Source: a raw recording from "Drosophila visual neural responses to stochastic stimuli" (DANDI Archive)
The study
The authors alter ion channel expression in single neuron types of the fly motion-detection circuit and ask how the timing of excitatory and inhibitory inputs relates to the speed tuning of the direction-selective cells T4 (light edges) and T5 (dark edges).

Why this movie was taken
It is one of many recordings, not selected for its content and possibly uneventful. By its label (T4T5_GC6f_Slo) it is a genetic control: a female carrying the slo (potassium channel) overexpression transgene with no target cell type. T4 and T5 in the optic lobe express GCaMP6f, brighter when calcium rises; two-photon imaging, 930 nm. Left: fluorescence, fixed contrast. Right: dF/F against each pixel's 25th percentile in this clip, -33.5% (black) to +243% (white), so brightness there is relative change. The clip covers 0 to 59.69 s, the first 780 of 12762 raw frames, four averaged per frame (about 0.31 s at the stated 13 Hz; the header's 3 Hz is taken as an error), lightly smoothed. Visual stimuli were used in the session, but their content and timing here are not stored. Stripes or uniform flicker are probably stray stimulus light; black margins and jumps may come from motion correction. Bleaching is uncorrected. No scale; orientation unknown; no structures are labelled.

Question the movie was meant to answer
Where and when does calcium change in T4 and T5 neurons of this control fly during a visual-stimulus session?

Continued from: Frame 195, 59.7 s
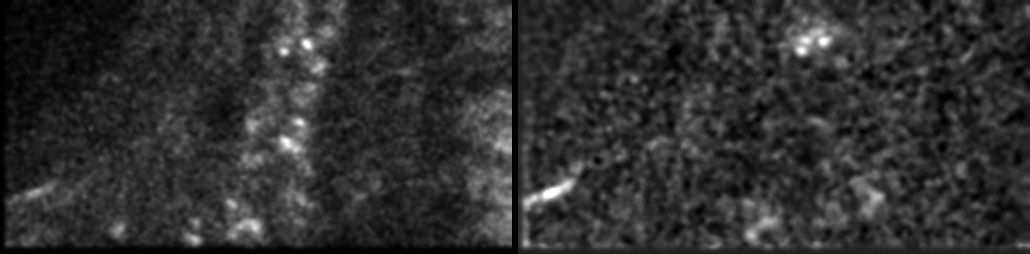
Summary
T4 and T5 neurons compute the direction of moving light and dark edges, respectively, by comparing differently timed excitation and inhibition, as known from other work. In this control fly, a few labelled structures responded in bouts while most stayed close to baseline. In the first seconds a patch at the outer edge, another in the dim gap and a thin neurite were raised together, then subsided by about 5 s. At 8.6 s an outer neurite became active and stayed raised for more than seven seconds, while a patch and a strip segment rose and decayed within about 0.6 s. The outer and gap patches rose together again at 25.5 s. An oblique neurite peaked at 31.4 s, then a cluster beside the upper strip peaked at 32.6 s, with the curved and outer neurites. The cluster and those two neurites were active again from about 57 s. The outer neuropil brightened weakly, by about 9-20%, at each of the three main onsets. Between episodes, including at 40.9 s, the cells were largely quiet. Tissue shift and slow focus drift account for many lesser spots.

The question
The movie answers where and when fairly well. Calcium rose in a few dendrites, terminals or axons: the upper cluster and curved neurite at 32-33 and 57-58 s, the outer neurite from 8.6, 32.6 and 56.9 s, the oblique neurite at 31.4 s, and the paired patches near 1 and 25.5 s. These rises persist once tissue shift is removed, and the outer neurite is distinct from the curved process seen at rest beside it. The main onsets recur about every 24-25 s, and five other control flies become active at similar times (7.7-9.8, 31.4-34.5 and 55.7-58.2 s), so a common stimulus schedule probably drives them. The movie cannot say whether T4 or T5 responded, in which layer, or to what stimulus. As a control clip, it says nothing about Slo's effect.

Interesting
First, the order repeated: the upper cluster rose first, the curved neurite followed by about 0.3 s, and the bead beyond the cluster peaked 0.3 to 1 s after the cluster did, in both episodes about 24.6 s apart. The same cells were probably driven in turn by a repeating stimulus. Aligning all raw frames to a recovered stimulus log would test this; sparse labelling would test cell identity. Confidence is fairly high in calcium and recurrence, lower in shared identity.

Second, the patches at the outer edge and in the dim gap rose together twice, although they lie apart. They may be matching points of two T4/T5 arbor sheets viewing the same part of space. Mapping receptive fields at both sites would test this; confidence is moderate.

Third, the outer neurite's activity outlasted the cluster's at 57 s and lasted for seconds after 8.6 s, but it cleared within about 1.5 s after 32.9 s. Drive of varying duration is likely; a change of depth could contribute. Volumetric imaging with a calcium-insensitive red marker would separate these.

